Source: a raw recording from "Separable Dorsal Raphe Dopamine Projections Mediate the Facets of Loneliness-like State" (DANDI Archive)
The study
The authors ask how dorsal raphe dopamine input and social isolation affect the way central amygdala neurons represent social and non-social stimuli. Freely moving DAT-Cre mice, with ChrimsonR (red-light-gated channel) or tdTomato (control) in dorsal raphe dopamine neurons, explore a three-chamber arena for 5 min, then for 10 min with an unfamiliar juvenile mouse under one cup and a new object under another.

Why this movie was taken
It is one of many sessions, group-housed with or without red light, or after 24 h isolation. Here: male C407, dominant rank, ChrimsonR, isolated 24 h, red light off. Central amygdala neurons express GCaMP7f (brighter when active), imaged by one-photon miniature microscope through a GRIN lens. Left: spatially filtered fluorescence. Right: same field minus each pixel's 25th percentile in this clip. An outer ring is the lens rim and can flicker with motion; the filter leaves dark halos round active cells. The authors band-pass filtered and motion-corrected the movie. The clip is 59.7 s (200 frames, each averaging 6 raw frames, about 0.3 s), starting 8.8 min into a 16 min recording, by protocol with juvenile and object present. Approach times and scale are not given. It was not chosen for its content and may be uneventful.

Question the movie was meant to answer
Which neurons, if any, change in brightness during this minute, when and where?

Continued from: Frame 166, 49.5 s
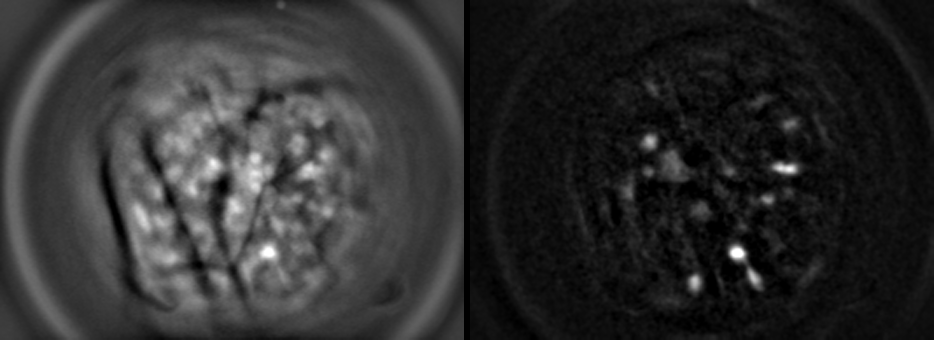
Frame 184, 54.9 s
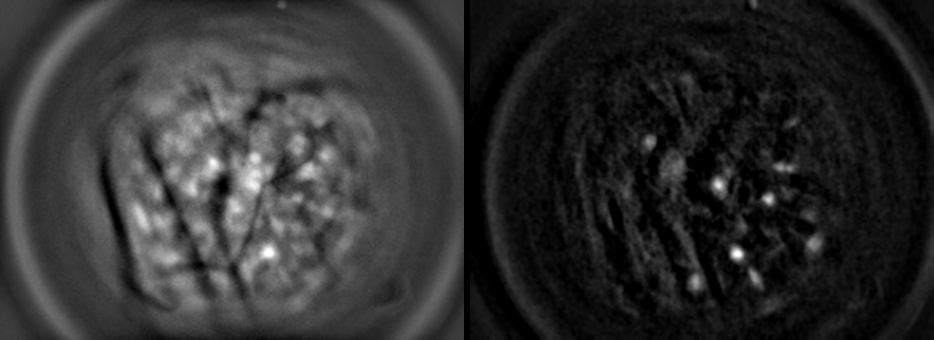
Firing moves from the tissue-edge pair to the small neuron beneath it, then to the centre. The small neuron's burst is confirmed: it climbs to about 51.5 s, then loses about a quarter by 53.4 s, slower than GCaMP7f clearance alone, so it is probably still spiking as its firing tapers. The edge neuron and its touching partner dim. This is another overlapping handover that inhibition or separate inputs could explain.

In the centre, a weak signal beside the fading central neuron's remnant strengthens from about 52-53 s and is compact and bright by 54.9 s. It lies more than a cell diameter from that remnant, so it is a different neuron. A cell near the tissue margin is faint by 54.0 s and rounded by 54.9 s, a provisional burst.

The junction-side cell stays among the brightest, though it has lost about a third of its peak. Several cells dim together at 54.9 s as vessel outlines reappear, so focus may contribute. The broad signal by the oblique vessel fades in still tissue but returns with this movement, weakening my use of it as independent neural activity.

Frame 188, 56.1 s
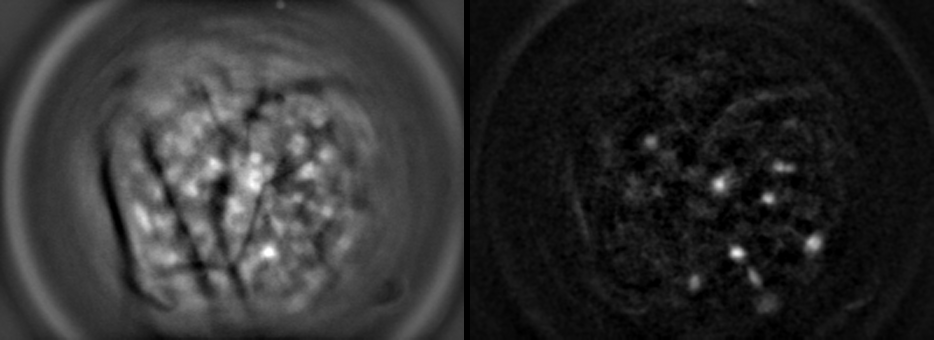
The tissue-margin neuron that I called provisional is firing: it keeps brightening to 56.1 s while the vessel streaks fade, so movement does not explain its rise. This climb over about 2 s probably reflects repeated spiking. Below the elongated cell, toward the lower tissue margin, a weaker signal emerges by about 55.5 s and is rounded at 56.1 s. Its soft outline suggests a deeper, out-of-focus neuron, and it lies where a soft, steady cell was active around 23-33 s, so it is probably that cell firing again.

The new central neuron, the junction-side cell and the small neuron beneath the tissue-edge pair all stay visible as the tissue settles. Their firing probably continues, with the junction-side cell and the small neuron still easing. The neuron by the lower junction dims, so its long bout may be tapering, while the elongated cell fades only a little. New firing therefore adds to the active set without general suppression.

The broad signal by the oblique vessel fades, flickers back faintly and breaks up, further weakening the case for a neuron there.

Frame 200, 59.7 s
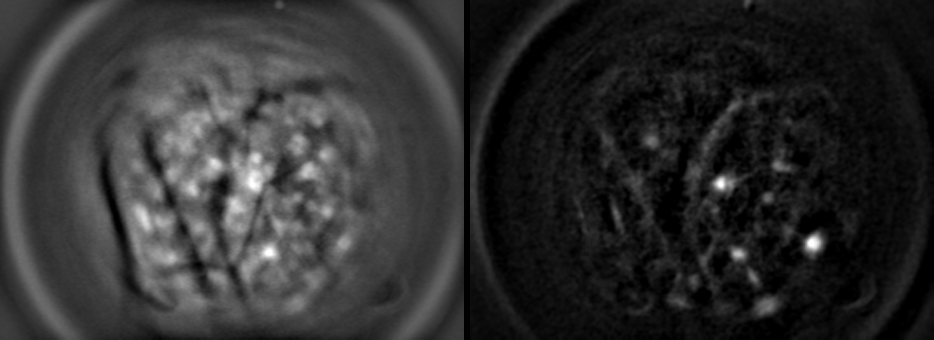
Firing concentrates in two separated neurons as older bouts wind down. The tissue-margin neuron becomes the brightest cell by about 58 s and stays brightest to 59.7 s, while the central neuron strengthens slightly to 57.9-58.5 s and then holds. GCaMP7f would have faded within this interval without further spikes, so both are probably firing repeatedly. The soft signal at the lower margin also brightens by 58.5 s and persists, which favours a real, deeper neuron, although its final stretching coincides with movement.

The small neuron beneath the tissue-edge pair fades steadily. The junction-side cell continues the decline it began near 46 s, to less than half its peak, and the neuron by the lower junction also dims. Their gradual declines fit tapering spiking. The long bands along the oblique and central vessels grow with rim flicker, so they are probably motion.

Over the minute, sparse neurons fired in staggered, overlapping bouts with no field-wide burst. Several fired more than once, and more were active together after about 40 s than in the first half-minute. Without approach times, none of this can be assigned to the juvenile or the object.

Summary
Central amygdala neurons are mostly GABAergic and inhibit one another. GCaMP7f brightens with the calcium that enters during spiking and fades within about a second or two of silence, so signals lasting many seconds probably mean repeated firing. Over the minute neurons fired in staggered, overlapping bouts, with about two strong signals at a time in the first half-minute and about seven after 40 s. Four were lit at 0 s. An edge neuron beyond the lower junction dominated from about 1.5 to 9 s and then tapered. An oblique-vessel neuron and a distant partner rose together near 14.4 s, and an upper-tissue neuron followed at 18.9-22.5 s. Activity moved beyond the lower junction (23-28 s), to the thin branching vessel (28-30 s) and to a tissue-edge cluster (30-33 s). Then a junction-side cell rose from about 34 s to a peak near 46 s and declined slowly, while upper oblique-vessel, central and tissue-edge neurons took turns. A different central cell and a tissue-margin neuron dominated the end. Several cells fired more than once in the same place. No field-wide burst appeared. Red light was off, though blue imaging light can partly activate ChrimsonR (PMC6066578), so stray drive cannot be excluded.

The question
Partly answered. The movie clearly shows that individual neurons change brightness, and where and roughly when. The oblique-vessel neuron and its distant partner are bright at 17.1 s; the tissue-edge cluster and cells beneath it at 32.7 s; the tissue-edge, junction-side and upper oblique-vessel neurons at 43.5 s; and the central and tissue-margin neurons at 59.7 s. These are compact signals that build and fade in place. Long bands along vessels, as at 0 and 59.7 s, are probably motion, and some weak spots remain unresolved. The brightest cells are clipped for part of 40-54 s, so flat tops there are not true plateaus. Spike counts are uncertain. A clip of the same field when this mouse was group-housed, red light off, also shows sparse, shifting activity. Without approach times and more sessions, no bout can be linked to the juvenile, the object, isolation or dopamine.

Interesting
1. The junction-side cell stayed lit from about 34 s to the end, climbing for about 12 s and falling for about 14 s, while many others had shorter bouts. It could carry a slowly changing state such as arousal, or receive sustained input. The persistence is clear; its meaning is a guess. Test: extract its trace over the whole session, align it to behaviour, and identify its cell type.

2. Close neighbours took over from one another, near the thin branching vessel (26-29 s) and at the tissue edge (46-54 s). The same small neuron took over both times, and it had also fired from about 7 s without those neighbours. Local inhibition could do this, but separate inputs could too. Confidence is low. Test: compare handovers with time-shuffled traces after demixing, then stimulate single cells while imaging neighbours.

3. Two separated neurons rose and faded together (14.4-22.5 s), but the oblique-vessel one also fired at about 2-9 s and 44-50 s without that partner. The lower-junction neuron and the elongated cell below the junction-side cell also followed closely similar courses after 42 s. Neurons may therefore join changing partners and not fixed pairs. Confidence is low, with so few events. Test: measure pair correlations across sessions after removing motion and neuropil.

